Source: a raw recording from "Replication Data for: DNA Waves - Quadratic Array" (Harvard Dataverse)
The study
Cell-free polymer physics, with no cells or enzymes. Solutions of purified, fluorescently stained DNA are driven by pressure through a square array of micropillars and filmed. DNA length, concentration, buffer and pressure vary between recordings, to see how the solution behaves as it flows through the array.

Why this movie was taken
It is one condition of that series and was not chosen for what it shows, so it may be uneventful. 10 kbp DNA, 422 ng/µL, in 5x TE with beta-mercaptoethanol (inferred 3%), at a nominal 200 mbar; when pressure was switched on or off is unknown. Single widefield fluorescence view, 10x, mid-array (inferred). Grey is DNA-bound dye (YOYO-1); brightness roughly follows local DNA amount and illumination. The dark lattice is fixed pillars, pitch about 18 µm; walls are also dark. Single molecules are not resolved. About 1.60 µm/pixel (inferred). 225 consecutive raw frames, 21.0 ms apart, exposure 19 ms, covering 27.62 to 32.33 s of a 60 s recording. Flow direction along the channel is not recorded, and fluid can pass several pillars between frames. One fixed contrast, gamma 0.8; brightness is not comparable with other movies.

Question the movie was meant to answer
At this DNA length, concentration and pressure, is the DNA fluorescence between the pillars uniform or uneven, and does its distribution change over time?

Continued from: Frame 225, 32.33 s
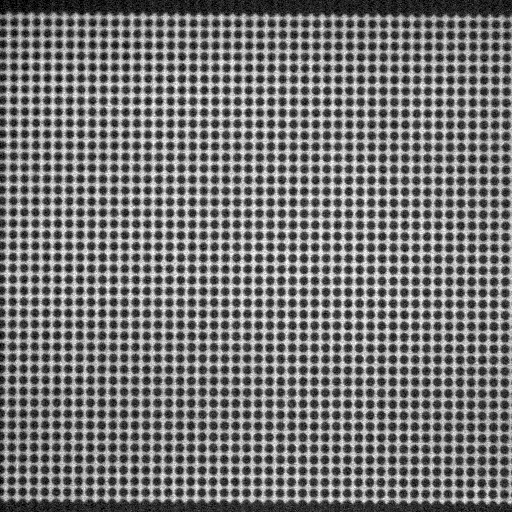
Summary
The system is a purified solution of 10 kbp DNA coils that probably overlap (about three times the overlap concentration, taking 140 µg/mL from related work in weaker buffer [PMC9611613]) but entangle only weakly. Pressure drives it between fixed pillars, where flow should deform the coils while entropy recoils them. In longer chains, stored elastic stress can destabilise such flows and gather DNA into waves [PMC10893274].

From 27.62 to 28.21 s, the DNA filled the gaps evenly, but nothing clearly showed whether it was moving. Between 28.46 and 28.86 s, a bright clump crossed to the downstream edge along one lane at about 2.0 mm/s, without stalling, changing lanes or lengthening. A fainter clump, six lanes away, crossed the same way from 28.57 to 28.93 s at about 2.2 mm/s. Much fainter streaks, found only by following them through many frames, crossed other lanes in the same direction at 2.4 to 2.5 mm/s near 28.1–28.5, 29.2–29.8 and 30.9–31.3 s. Flow was therefore straight and steady along every path followed, and continued for most of the movie; after about 31.3 s it is inferred. The DNA stayed even. Probably the short chains store too little stress, against osmotic resistance, to become unmixed; neither stress nor stretching was measured.

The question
At this DNA length, concentration and pressure, the fluorescence is uniform apart from the fixed pillar pattern and mild, stationary shading that is probably illumination. Its distribution did not visibly change over 4.7 s; the passing clumps were local exceptions. The movie answers clearly for flowing DNA and for bands several pillars wide: frames at 27.62, 28.86, 29.39, 31.74 and 32.33 s show the same even signal, and a drifting band 2 to 3% brighter than its surroundings should have been detected. At the scale of single pillars the answer is less certain, because a steady difference of about 8% between sheltered gaps and throats could be DNA or optics. Fainter, faster or depth-dependent unevenness, and slow change across the full 60 s, remain untested.

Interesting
1. All tracers kept to their lanes at 2.0 to 2.5 mm/s. This could mean the flow stays laminar although fast fluid passes a pillar about every 7 to 9 ms, probably less than the chains' relaxation time in this crowd. In recordings of the same field, streaks moved at about 0.9 mm/s at 100 mbar and, less certainly, about 7 mm/s at 500 mbar. Speed thus rises somewhat faster than pressure, as shear thinning would produce. I am confident of the straight tracks, less so of the scaling, which rests on few tracers. Sparse beads filmed at higher speed, with relaxation times from rheology, would test it.

2. The two bright clumps each survived over 40 pillar passages without visible stretching. They could be compact DNA aggregates or stained debris; I am sure they moved, but not what they are. Filtering the sample, or adding DNase with the magnesium it needs and the chelating EDTA allowed for, would help distinguish these.

3. No rims or wakes developed around pillars, suggesting little adsorption or trapping. Yet the sheltered gaps between successive pillars along a lane were steadily about 8% brighter than the throats between side-by-side pillars, and only about 1% brighter in the same field at 100 mbar. This could mean a slight DNA surplus in slow fluid, or chains aligning in the throats and fluorescing less, but focus differed between the recordings and could explain it. I am sure of the difference, not its cause. Confocal and polarised imaging near pillars, with pressure stepped at fixed focus, would test this.

